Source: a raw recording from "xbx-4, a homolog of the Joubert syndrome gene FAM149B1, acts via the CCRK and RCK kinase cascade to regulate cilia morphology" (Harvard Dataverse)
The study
The authors examine XBX-4, the C. elegans homolog of the Joubert syndrome protein FAM149B1, in sensory cilia. The deposit holds time-lapses of GFP-tagged XBX-4 in AWA, amphid and phasmid cilia, in wild type and in mutants lacking normal DYF-18 (the worm CCRK kinase), with kymographs and particle velocities.

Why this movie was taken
It is one of many recordings made to look for and measure XBX-4 movement in cilia in the two genotypes. All recordings were deposited, including those filed as not moving or discarded, so movement should not be assumed. It shows the head of a live dyf-18(ok200) worm at the cilia of the AWA olfactory neuron. Grey is XBX-4::GFP from a gpa-4-derived AWA promoter (promoter and tag order inferred from the file name); dendrites and autofluorescence may also appear. Single plane, 226 frames, 0.301 s apart, 0 to 67.7 s; 512 x 512 px, 0.133 µm per pixel. No stimulus is recorded; age, immobilisation and orientation are unknown. Lightly smoothed, fixed contrast with gamma 0.52, no bleach correction; bright spots may clip. The stack was probably motion-aligned, so edge shifts or whole-image jumps may be artefacts.

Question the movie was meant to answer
How is XBX-4::GFP distributed in AWA cilia of a dyf-18 mutant, and does any of it move along them; if so, in which direction and how fast?

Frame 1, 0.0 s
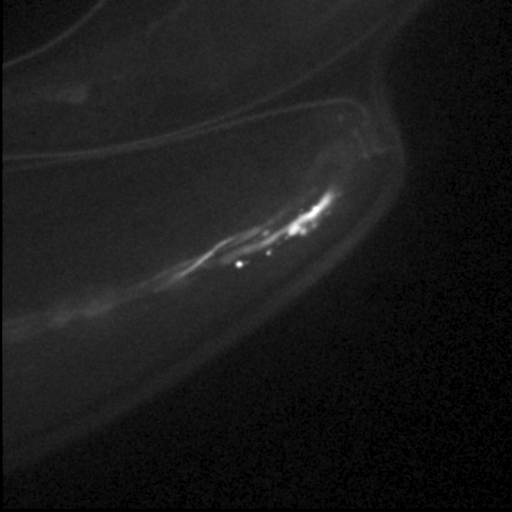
The paired AWA neurons detect attractive odours. Each sends a dendrite to the nose, ending in a cilium that, in wild type, normally branches into an elaborate membrane-rich fan wrapped by amphid sheath glia. In worm cilia generally, intraflagellar transport (IFT) builds and maintains the axoneme: kinesin-2 motors carry trains toward the tip and dynein returns them, typically at around a micrometre per second. DYF-18/CCRK is a kinase known to help control cilium length, form and IFT. Here it is defective, and the recording asks where XBX-4 settles and whether any of it travels.

At the start, XBX-4 is concentrated in a stretch of roughly 8 µm behind the nose tip, probably ciliary, although no marker defines the cilium base. Dimmer processes trail behind it, and a second process runs alongside; these may be dendrites or proximal parts of the two AWA endings. The strong stretch is lumpy and flanked by small puncta, suggesting local accumulation or an irregular ending, though overlapping branches and clipping could also produce this. Two isolated puncta lie beside the dimmer process and could be vesicles, material in glia or autofluorescent granules. A single frame cannot distinguish moving from stationary protein.

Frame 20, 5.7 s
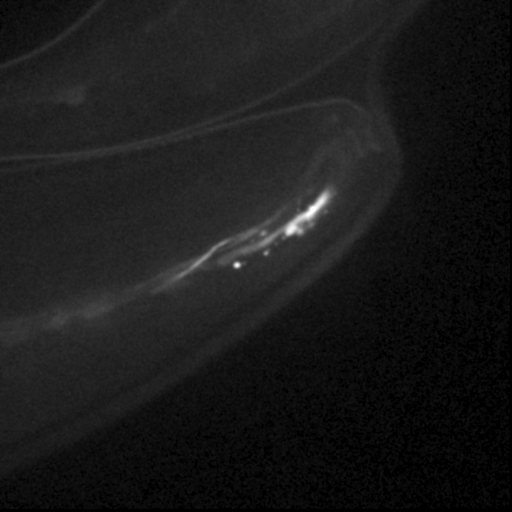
XBX-4 travels along the neighbouring process while the large deposits of the strong AWA ending stay put. Faint particles, only about a tenth brighter than the process around them, run rearward, away from the nose, at about 1.2 µm/s, and one crosses several micrometres of it in the first few seconds. No forward stream stands out. That speed and steadiness fit motor transport. What it means depends on the process: in an AWA dendrite it would be traffic back to the cell body, as described for the receptor ODR-10 (PMC11593760), whereas in a bent-back cilium it could be heading for the tip.

The strong stretch keeps its lumps and rear swelling, and the two isolated puncta hold their places beside the other dim process. These deposits are probably retained protein or, for the isolated puncta, material outside the cilium; faint trains could still pass unseen in the near-saturated stretch. The nose and fluorescent processes shift together by roughly half a micrometre, which fits small head movement.

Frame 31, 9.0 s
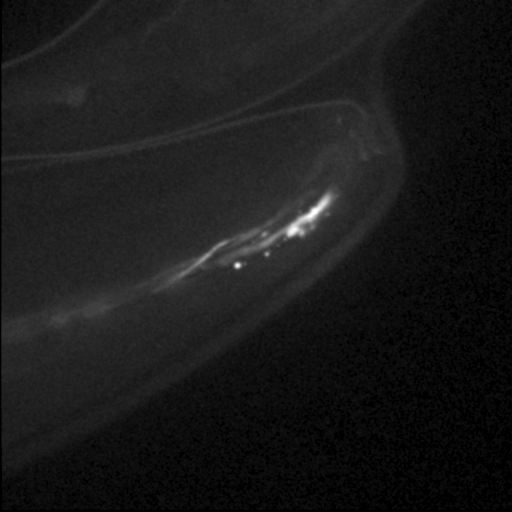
Faint XBX-4 particles keep running rearward along the neighbouring process, at about 1.1 µm/s, while the deposits of the strong AWA ending do not travel. Two weak particles pass the middle of that process in these 3.3 s, and no forward stream stands out. This supports steady one-way transport, though whether it leads to the cell body or to the tip of a bent cilium depends on what the process is.

The rear swelling of the strong stretch, the small puncta flanking it, the isolated puncta and the punctum between the two dimmer processes keep their order and spacing, so the conspicuous deposits are retained. The nose shifts by about 0.6 µm and the front of the strong stretch by about 0.4 µm, while the brightest isolated punctum barely moves. The distance from that punctum to the front stays nearly the same, so this is probably slight flexing of the head rather than ciliary growth. Faint trains inside the bright stretch remain possible.

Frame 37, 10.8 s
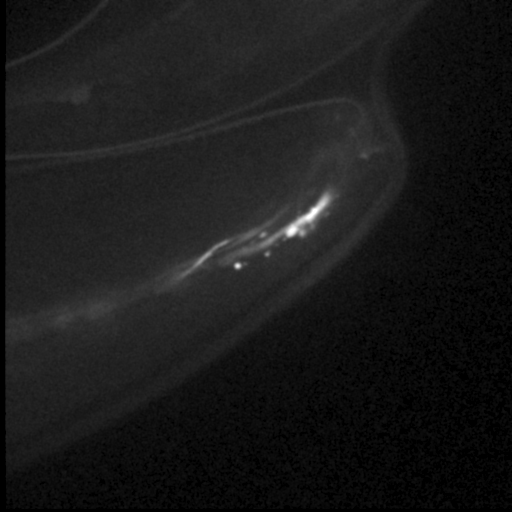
The neighbouring process still carries faint XBX-4 rearward, at about 1.3 µm/s, while the strong AWA ending keeps its deposits in place. One weak particle passes the middle of that process in these 1.8 s. The interval is short, so the speed is rough, but it continues the earlier one-way stream.

The rear swelling, the flanking puncta and the isolated puncta keep their spacing to within a few tenths of a micrometre, which adds modestly to the view that they are retained; slow or intermittent movement is not excluded.

The dimmer processes look different: the neighbouring process shows a clearer thin extension toward the nose, while the dendrite-like tract behind blurs. Small structures at the nose tip change too, so the head has probably tilted or shifted slightly through focus, bringing different parts of the processes into the plane. XBX-4 redistribution or growth explains such simultaneous changes along the head less well.

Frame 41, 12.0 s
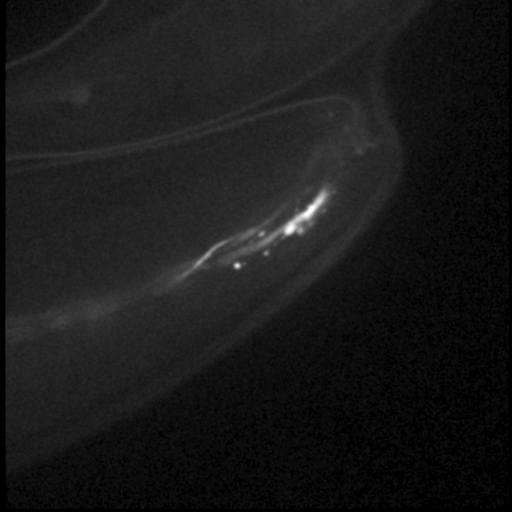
The worm's head flexes slightly while the AWA endings carry their XBX-4 deposits with it. The brightest isolated punctum stays put, the rear swelling shifts by about 0.4 µm, the front of the strong stretch by about 0.5 µm, and the nose-tip structures by about 0.9 µm. This movement grows toward the nose and runs mainly across the ending, while the distance from that punctum to the front end is almost unchanged. That is a swing of a few degrees, probably from weak muscle activity or passive settling; the flanking puncta swing with the strong stretch, consistent with attachment to the ending or nearby tissue.

Through the swing, a faint particle in the neighbouring process continues rearward at about 1.4 µm/s. Over only 1.2 s and during movement this is weak evidence by itself, but it has the direction and speed of the earlier traffic. No deposit in the strong stretch advances, although faint trains there could be hidden. Some faint puncta sharpen and fade, most simply through focal change.

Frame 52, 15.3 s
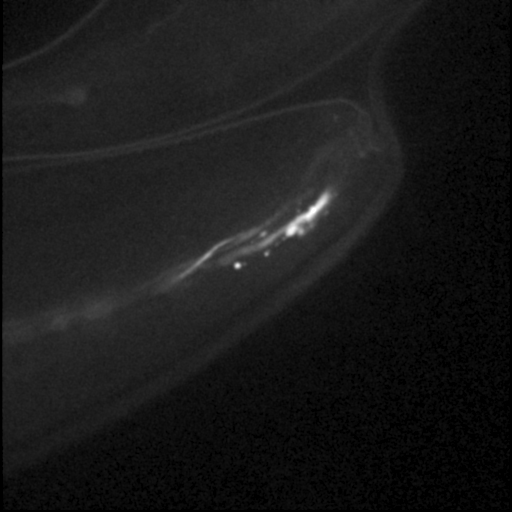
XBX-4 particles again run rearward along the neighbouring process, at about 1.4 µm/s, while the strong AWA ending keeps its deposits and the head makes another small swing. The particles stand out only faintly, and no forward stream appears, so traffic there is still one-way. Because it keeps its direction while the head swings back and forth, flexing cannot account for it.

The brightest isolated punctum barely moves, while the rear swelling shifts by about 0.3 µm, the front of the strong stretch by about 0.4 µm and the nose-tip structures by about 0.6 µm, partly undoing the previous swing. The distance from that punctum to the front is nearly unchanged, so the ending has turned slightly without growing or shortening. The punctum between the two dimmer processes shifts only about 0.2 µm. Persistence of these deposits over 15 s favours retention, although weak trains in the bright stretch could still be hidden.

The neighbouring process looks more continuous toward the nose and the lumps in the posterior tract look clearer, probably through slight tilt.

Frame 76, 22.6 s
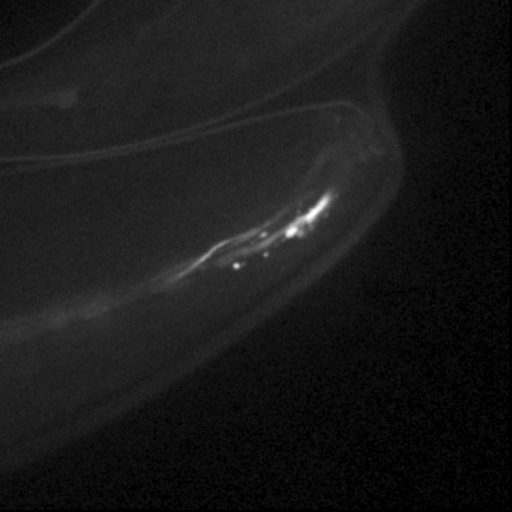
The neighbouring process keeps sending XBX-4 rearward for another 7 s, at about 1.2 µm/s, with at least two clearer particles passing its middle, near 18 and 22 s. Nothing comparable moves forward. A process that exports in one direction for this long is probably being resupplied from ahead, or its return traffic is too faint or too diffuse to see.

The strong ending behaves differently. The isolated puncta, the punctum between the dimmer processes and the rear swelling each stay within about 0.3 µm of where they were, and the lumps keep their order. Over 22 s this strengthens the case that these deposits are tethered or accumulated, though slow turnover or faint trains in the bright stretch could escape notice.

The posterior tract blurs while a faint curved structure ahead of the endings becomes clearer, probably through slight tilt or focal drift rather than new growth.

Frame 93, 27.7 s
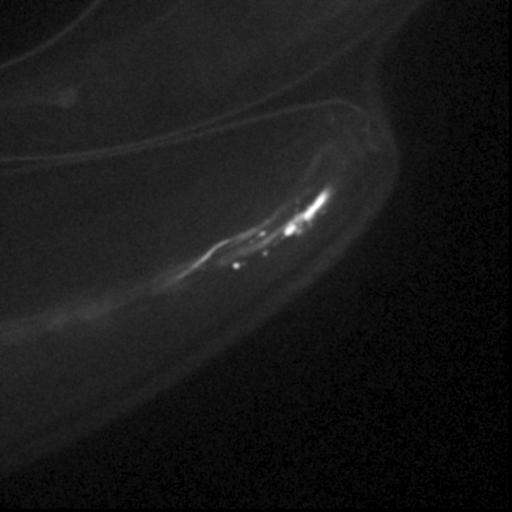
The front of the head rocks back and forth while the neighbouring process keeps carrying XBX-4 rearward at about 1.3 µm/s. Weak particles pass its middle near 25 and 26.5 s. They keep one direction while the head reverses, so flexing does not produce them and motor transport is the best reading.

The nose ends about 0.7 µm inward of its starting position, the front of the strong stretch follows by about 0.5 µm, the rear swelling by about 0.3 µm, and the brightest isolated punctum hardly moves. Displacement that grows toward the nose fits tissue flexing, perhaps from weak muscle activity, rather than ciliary shortening.

The flanking and isolated puncta keep their order, so the deposits of the strong ending remain retained, without excluding faint trains in the bright stretch. The front of that stretch looks smoother and a tiny spot ahead of it fades, probably through slight tilt or focal change.

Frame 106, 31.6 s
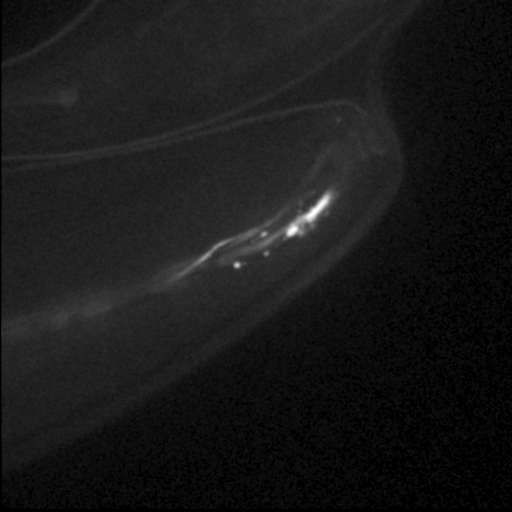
The worm's head swings back outward while rearward XBX-4 traffic in the neighbouring process continues more faintly. Weak particles still favour rearward movement at roughly 0.9 to 1.3 µm/s, and no forward stream appears. Focus shifts during the swing, so the weaker signal need not mean that fewer particles pass.

The nose moves out by about 0.7 µm, undoing the previous net retraction. The front of the strong stretch follows by about 0.4 µm and the rear swelling by 0.3 µm, whereas the brightest isolated punctum moves under 0.2 µm, so the ending has swung by a degree or two rather than grown. Its deposits keep their order, again favouring retained protein; weak trains inside the bright stretch could still be hidden.

The faint curved structure ahead of the endings, the nose-tip spot and the lumps in the posterior tract all become clearer as the head swings. Their recovery supports the view that such fading comes from tilt through focus, not redistribution of XBX-4.

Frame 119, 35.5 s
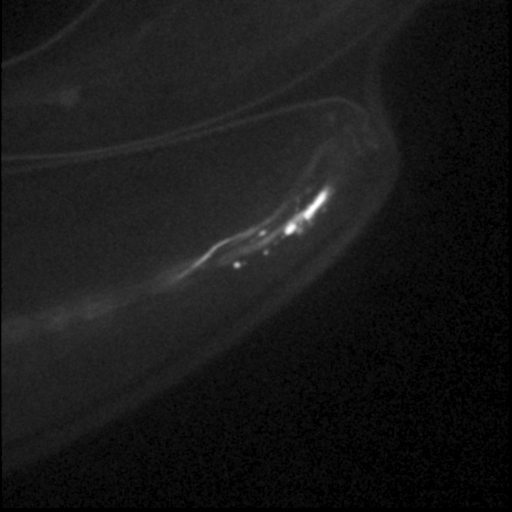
XBX-4 particles run rearward along the neighbouring process at about 1.3 µm/s while the head swings back inward. Two pass its middle, near 33 and 35 s, with no forward counterpart, so the one-way traffic recorded so far persists. The front of the strong stretch shifts by about 0.6 µm and the nose-tip structures by about 0.9 µm, while the rear swelling moves about 0.35 µm and the brightest isolated punctum hardly at all. This reversal of the previous outward swing fits tissue flexing. Within the strong ending the puncta keep their order and none advances; faint trains in the bright stretch remain possible.

As the head turns, the neighbouring process appears more continuous toward the nose, almost joining the faint curved structure ahead. If that join is real, the traffic would belong to a long process that bends near the nose, perhaps part of a cilium, rather than to a simple dendrite; overlapping tissue could look alike. The clearer view as the nose-tip spot blurs most likely reflects tilt through focus, not growth.

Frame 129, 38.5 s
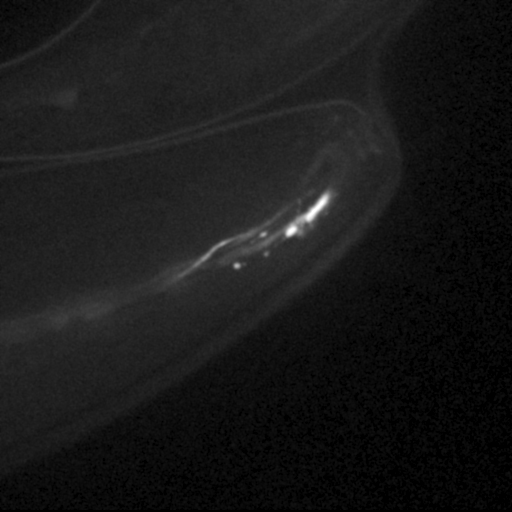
A conspicuous XBX-4 particle enters view in the neighbouring process and runs rearward at about 1.4 to 1.5 µm/s, starting alongside the strong ending near 36 s. It follows the same path and direction as the fainter traffic, and it keeps going through an outward swing of the head. It is a clear case of directed movement, whereas the strong ending's deposits stay in their arrangement.

The nose-tip structures move by about 0.7 µm, the front of the strong stretch by about 0.4 µm, the rear swelling by about 0.3 µm and the brightest isolated punctum hardly at all, so the ending has turned slightly, largely undoing the last swing. Weak trains in the bright stretch could still be hidden.

The faint structure ahead of the endings now looks like an arch with two limbs, one descending toward the front of the strong stretch and the other toward the neighbouring process. It could be a cilium bending back at the nose and joining the two, in which case rearward movement would lead toward its tip, or it could be nearby non-neuronal tissue.

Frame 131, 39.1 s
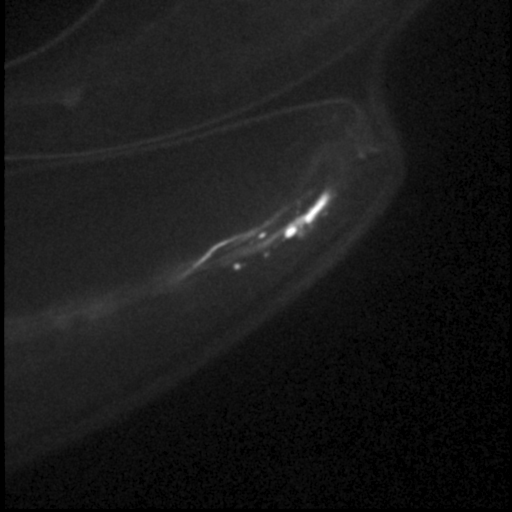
The conspicuous XBX-4 particle continues rearward through the middle of the neighbouring process, at about 1.4 µm/s, while the strong AWA ending and the worm's outer head surface slip past each other. The interval covers only 0.6 s, so the particle advances less than a micrometre here; it is its continuity with the earlier track that identifies it.

The nose outline shifts forward relative to the endings by about half a micrometre. The field border shifts by a similar amount, so the endings probably drew back slightly and image alignment re-centred on them. A brief contraction inside the head could do this, but no muscle is visible here. The rear swelling, the isolated puncta and the front of the strong stretch stay within about 0.2 µm of their places, so this slip is neither transport nor growth. A nose-tip spot sharpens while the arch-shaped structure fades, most simply because the tissue tilted through focus.

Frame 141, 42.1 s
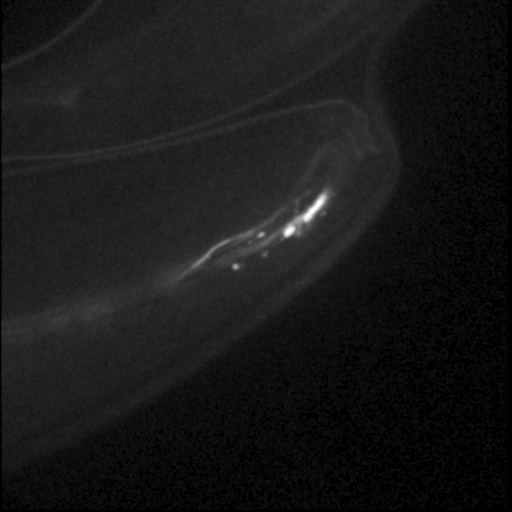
The conspicuous XBX-4 particle and fainter ones behind it run on rearward in the neighbouring process at about 1.2 µm/s, with nothing moving forward, while the strong AWA ending keeps its deposits. The nose surface draws back by roughly half a micrometre, whereas the rear swelling, the front of the strong stretch and the isolated puncta stay within about 0.25 µm, so this looks like local flexing of the nose.

The balance of brightness has also drifted since the start. The front of the strong stretch is about a quarter brighter, while the main isolated punctum has lost more than half its signal and the dim process behind the swelling more than 40%. Bleaching cannot brighten the front, so the focal plane has probably crept, favouring the front over the structures behind; XBX-4 moving forward is possible but no stream of it is seen there.

The arch ahead of the endings returns, and the nose-tip spot resolves into thin, fold-like lines. These may be cuticle lining the mouth rather than XBX-4, brought into view by tilt.

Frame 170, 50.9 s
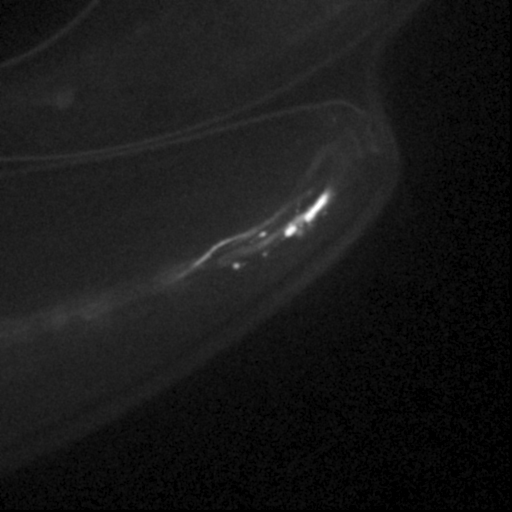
Rearward XBX-4 traffic in the neighbouring process is at its clearest in this interval: at least three particles pass its middle, near 43, 46 and 48 s, at about 1.3 µm/s. Individual tracks can be followed for several micrometres, and none runs forward. Tracks slow to about 0.9 µm/s toward the rear, which could be real slowing or the process dipping out of the focal plane. Repeated, evenly paced passages fit trains on microtubules better than random vesicle movement.

The strong ending again looks static beside this. The rear swelling, the isolated puncta and the punctum between the dimmer processes stay within about 0.25 µm, and the front within about 0.3 µm. The dimmer connection between the rear swelling and the rod-like front also persists. These deposits seem held at fixed sites, though faint trains there could be lost in the bright signal.

The neighbouring process and posterior tract look clearer by the end, so better focus may partly explain why the traffic is easier to see.

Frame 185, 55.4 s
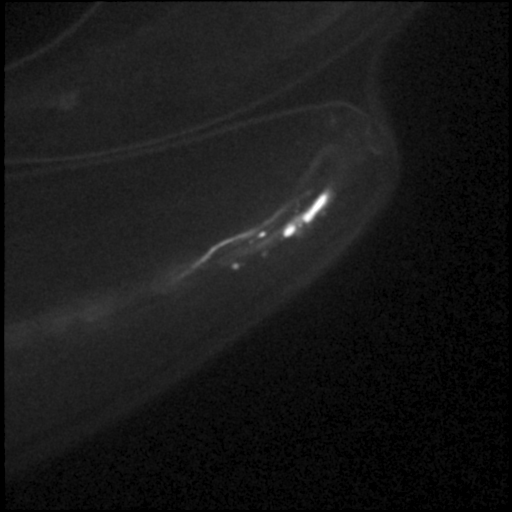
XBX-4 keeps running rearward along the neighbouring process, at about 1.4 µm/s, with a strong particle crossing its middle near 55 s and none going forward. The strong AWA ending holds its deposits: the rear swelling, the front of the strong stretch and the main isolated puncta stay within about 0.2 µm, and the nose-tip structures shift no more.

The focal bias seen earlier has grown. The front of the strong stretch is now nearly half again as bright as at the start, while the main isolated punctum has fallen to about a third and the dim process behind the swelling to about half. Such opposite changes, without any stream between those parts, fit a creeping focal plane better than redistribution.

A weak spot becomes visible about 1.7 µm behind the punctum between the processes, with no traceable path. Puncta flanking the front fade and the neighbouring process sharpens toward the arch, so refocusing probably explains the spot. The field border shifts by about half a micrometre as alignment follows the head.

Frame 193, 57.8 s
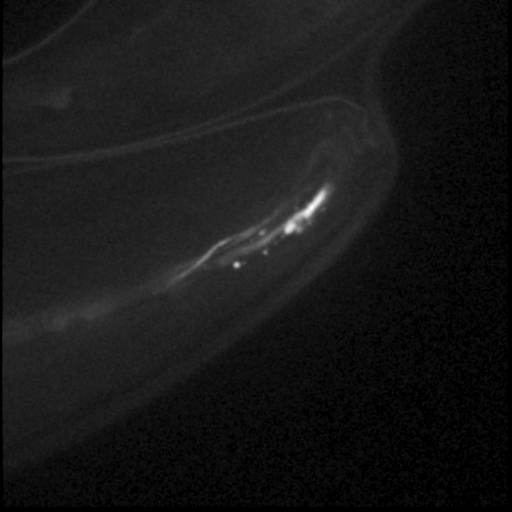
The AWA ending tilts or shifts through focus, and its view returns toward the one at the start of the recording. Little changes until 56.9 s. By 57.5 s the strong stretch has dimmed, the dim gap between its rear swelling and rod-like front has filled in with irregular, lobed signal, and the process behind the swelling has become clear along nearly 10 µm. Motors moving at about 1 µm/s could not fill that length in 0.6 s. The main isolated punctum also sharpens while the one between the processes dims, which fits a change of focal plane rather than protein moving one way. The nose-tip structures swing by about 0.8 to 0.9 µm and the strong stretch by about 0.5 µm.

The process now appears to run into the rear swelling, so it is probably the dendrite or proximal part of this same ending, and the dim gap was partly a matter of focus. The lobes could be short branches or membrane folds. Through the change, faint particles in the neighbouring process still run rearward, at about 1.1 µm/s; trains in the strong stretch remain undetected.

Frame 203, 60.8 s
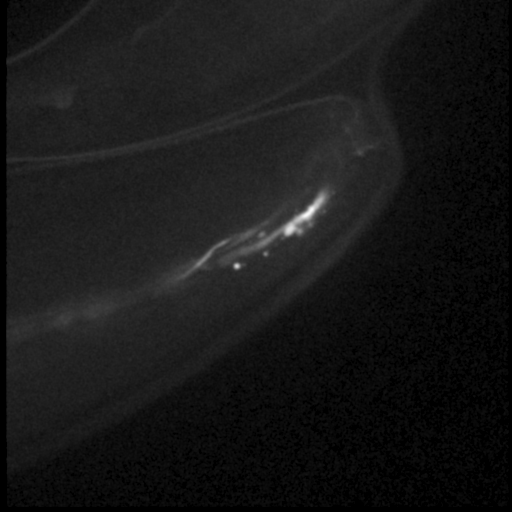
Rearward XBX-4 traffic in the neighbouring process survives the change of view, with a particle passing its middle near 58.4 s at about 1.2 µm/s and no forward stream. The traffic therefore does not depend on one focal setting.

The strong ending keeps its deposits while the surrounding head slips forward relative to them, mostly in the last 0.9 s. The nose advances by roughly half a micrometre, but the main isolated punctum, the punctum between the processes and the rear swelling stay within about 0.3 µm. The field border shifts with the nose, so the endings probably drew back slightly and alignment followed them. The bright front retreats by about half a micrometre, more simply through bending or tilt than ciliary shortening.

By 59.3 s, the process behind the swelling looks continuous with a narrow strand running into the front, with lobes along one side. This supports a single ending carrying short branches or membrane folds, though focus still shapes the view: the arch fades as the nose-tip folds return. Faint trains in this ending remain possible.

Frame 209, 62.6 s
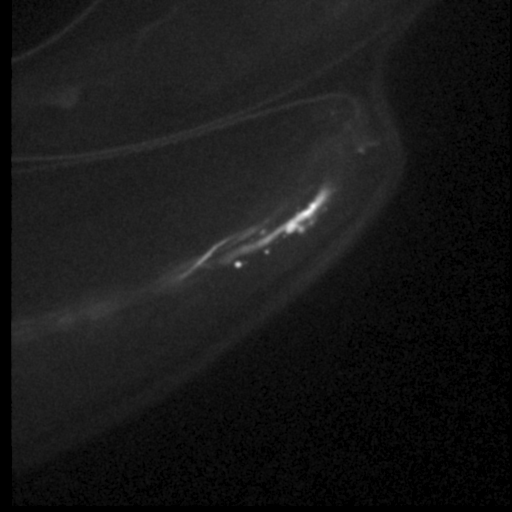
The neighbouring process continues to carry XBX-4 rearward, at about 1.2 µm/s, with a particle passing its middle near 62 s, although its front part is now dimmer. No forward stream appears. In the strong AWA ending nothing resolvable advances, including along the now clearer process leading into the swelling; a clearer view of that process thus has not revealed matching traffic, which favours a real difference between the two processes, but trains against its brighter background would be harder to see.

The main isolated punctum, the punctum between the processes, the rear swelling and the bright front shift together by only 0.3 to 0.4 µm, so their spacing is preserved, and the nose moves by about as much. The field border moves about 0.7 µm, as alignment would produce while following a retreating head. The lumps in the posterior tract blur, probably through focus rather than redistribution.

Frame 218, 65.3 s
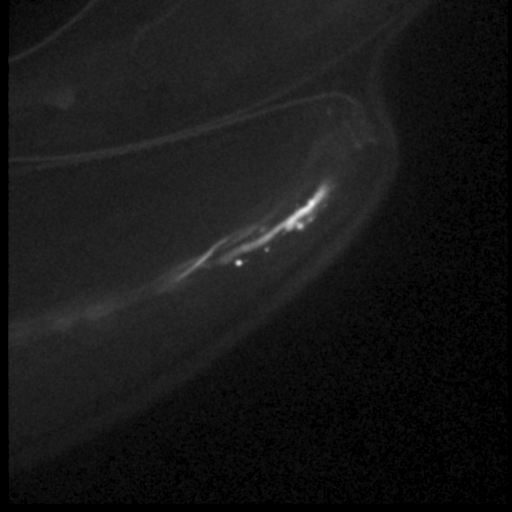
XBX-4 still runs rearward in the neighbouring process, at about 1.3 µm/s, with a weaker particle passing its middle near 64 s, while the worm's nose draws back by roughly 0.7 µm. The nose wavers, then retreats mostly near the end. The main isolated punctum and the one between the processes shift only 0.2 to 0.35 µm and the bright front swings about half a micrometre, so the ending moves with the tissue and its deposits stay in the same arrangement. Deposit shifts this small that grow toward the nose mark flexing; the particles, which cover micrometres along one process in one direction, mark transport.

The rear swelling looks slimmer and a flanking punctum stands out more distinctly beside it. The neck into the front is smoother, again suggesting one ending with small lobes or attached deposits, seen at a slightly different tilt. Faint trains in the strong stretch remain possible.

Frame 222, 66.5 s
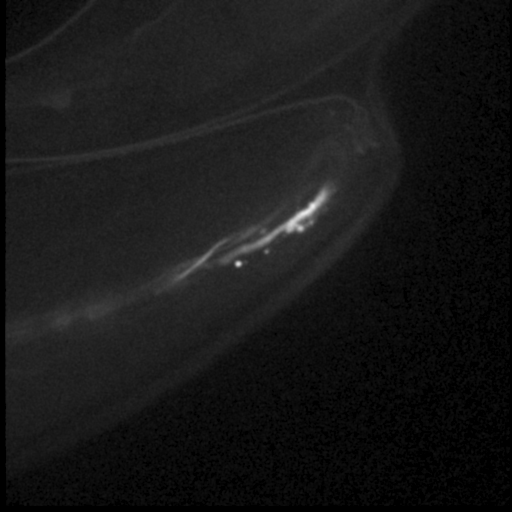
The worm's nose pushes back outward by about 0.6 µm, recovering much of its last retreat, while the AWA endings keep XBX-4 in the same arrangement. The main isolated punctum, the flanking puncta and the rear swelling shift by only about 0.1 to 0.3 µm together, and the bright front by about 0.4 µm, so tissue flexing explains this better than ciliary growth.

Rearward traffic in the neighbouring process cannot be separated from focal flicker in these 1.2 s. That is too short an interval, with too much movement, to say that it has stopped: at the earlier speed a particle would cover only about 1.5 µm. In the strong stretch nothing resolvable advances either, again favouring retained XBX-4, though faint trains there could still be hidden. The neighbouring process is slightly clearer toward the nose and the faint arch partly returns, probably through tilt.

